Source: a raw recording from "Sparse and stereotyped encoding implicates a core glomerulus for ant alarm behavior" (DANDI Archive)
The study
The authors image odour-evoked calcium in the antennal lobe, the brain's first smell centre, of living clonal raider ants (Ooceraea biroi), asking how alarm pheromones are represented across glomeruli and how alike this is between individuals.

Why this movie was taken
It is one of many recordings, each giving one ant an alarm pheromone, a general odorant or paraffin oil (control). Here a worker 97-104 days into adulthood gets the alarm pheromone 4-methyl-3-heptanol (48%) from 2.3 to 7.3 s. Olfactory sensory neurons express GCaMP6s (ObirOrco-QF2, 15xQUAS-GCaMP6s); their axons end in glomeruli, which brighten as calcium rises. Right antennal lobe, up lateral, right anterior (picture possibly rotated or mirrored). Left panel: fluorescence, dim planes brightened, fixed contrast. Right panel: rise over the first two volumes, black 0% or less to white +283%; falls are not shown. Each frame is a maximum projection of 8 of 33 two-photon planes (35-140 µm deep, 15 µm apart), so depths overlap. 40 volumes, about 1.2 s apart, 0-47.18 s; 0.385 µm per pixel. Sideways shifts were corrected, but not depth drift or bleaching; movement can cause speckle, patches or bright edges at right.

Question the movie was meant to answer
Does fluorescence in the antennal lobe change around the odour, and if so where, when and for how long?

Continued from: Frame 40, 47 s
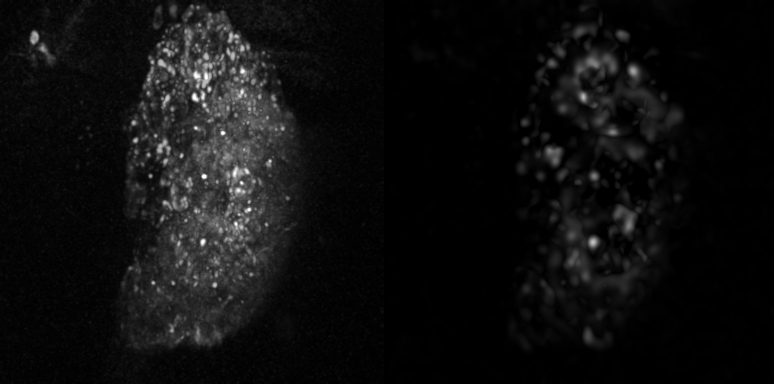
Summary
Odour receptors containing Orco drive sensory neurons in the antenna. Their firing brings calcium into axon terminals in antennal lobe glomeruli, where GCaMP6s reports it. The lobe was near baseline at 0 s. From 2 s, scattered gains and losses suggested the brain was shifting in depth. At 7-8 s, near nominal odour offset, calcium rose in two separated glomeruli: strongly in one at mid-lobe, more weakly in one at the medial edge. A small spot just anterior to the mid-lobe glomerulus rose with them, peaking at 12 s. The two main rises grew until about 18-19 s, then declined slowly, while other spots and the lateral ring came and went with repeated depth shifts.

The decline is clear once moments at similar depth are compared. From 28 to 47 s the lateral ring loses about a quarter of its rise, which slow bleaching could explain, while the mid-lobe rise loses about two thirds. At the depth nearer the start, the mid-lobe rise also falls steadily across 27, 36 and 39 s. Calcium therefore fell slowly without quite reaching baseline. In a second recording of this ant with the same pheromone, the same three sites rise at about the same time and the two main ones decay similarly slowly, so movement is not their cause.

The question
Yes, in a few places. Fluorescence rises in a compact mid-lobe glomerulus, starting at about 7 s, averaging about 140% over baseline at 8 s and more than 200% at 18-19 s. It falls to half by about 35-38 s and to roughly a quarter of its peak at 47 s, so it outlasts nominal offset by some 40 s. The medial-edge glomerulus starts together with it; its anterior lobe peaks near 18 s, halves by about 27 s and is close to baseline at 47 s, while its posterior lobe flickers with focus. The anterior spot is a weak, shorter response. Onset is about 5 s after nominal odour onset. A delay in odour arrival is likelier than an off-response, because the mid-lobe glomerulus responds to the related ketone from 6 s, before the valve closes. Weaker rises elsewhere mostly follow tissue movement. A paraffin oil trial in another ant shows no comparable rise at 7-8 s, only shifts and patches that grow slowly with drift. Without paraffin oil in this ant, and with only some planes shown, odour specificity and the full set of responders stay incompletely known.

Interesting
1. The response greatly outlasts the odour pulse. At 48%, pheromone may linger on the antenna, or the sensory neurons may keep firing; a prolonged alarm signal could be useful to the ant. In fruit flies, sensory axon calcium can also outlast an odour (PMC5960692). I am sure of the persistence, not of its cause. Antennal recordings with a photoionisation detector, across several concentrations, would separate these.

2. The responding glomeruli differ in tuning. In this ant's recording with 4-methyl-3-heptanone, the mid-lobe glomerulus responds strongly, but the medial-edge glomerulus and the anterior spot do not. Earlier work describes one alarm glomerulus responding to both compounds and another to the alcohol but not the ketone (PMC11265976). The mid-lobe and medial-edge glomeruli could be these, but that is a guess from tuning; matching their positions across several ants and repeated ketone trials would test it.

3. Brain movement begins near valve opening and repeats throughout, including a shift away at 28 s and a return at 39 s. A similar early step appears in most of the recordings compared, including one with only paraffin oil, so an alarm reaction is not needed to explain it; airflow, settling at the start of recording or ordinary movement could do it. Filming the body during paraffin and pheromone trials would test this.

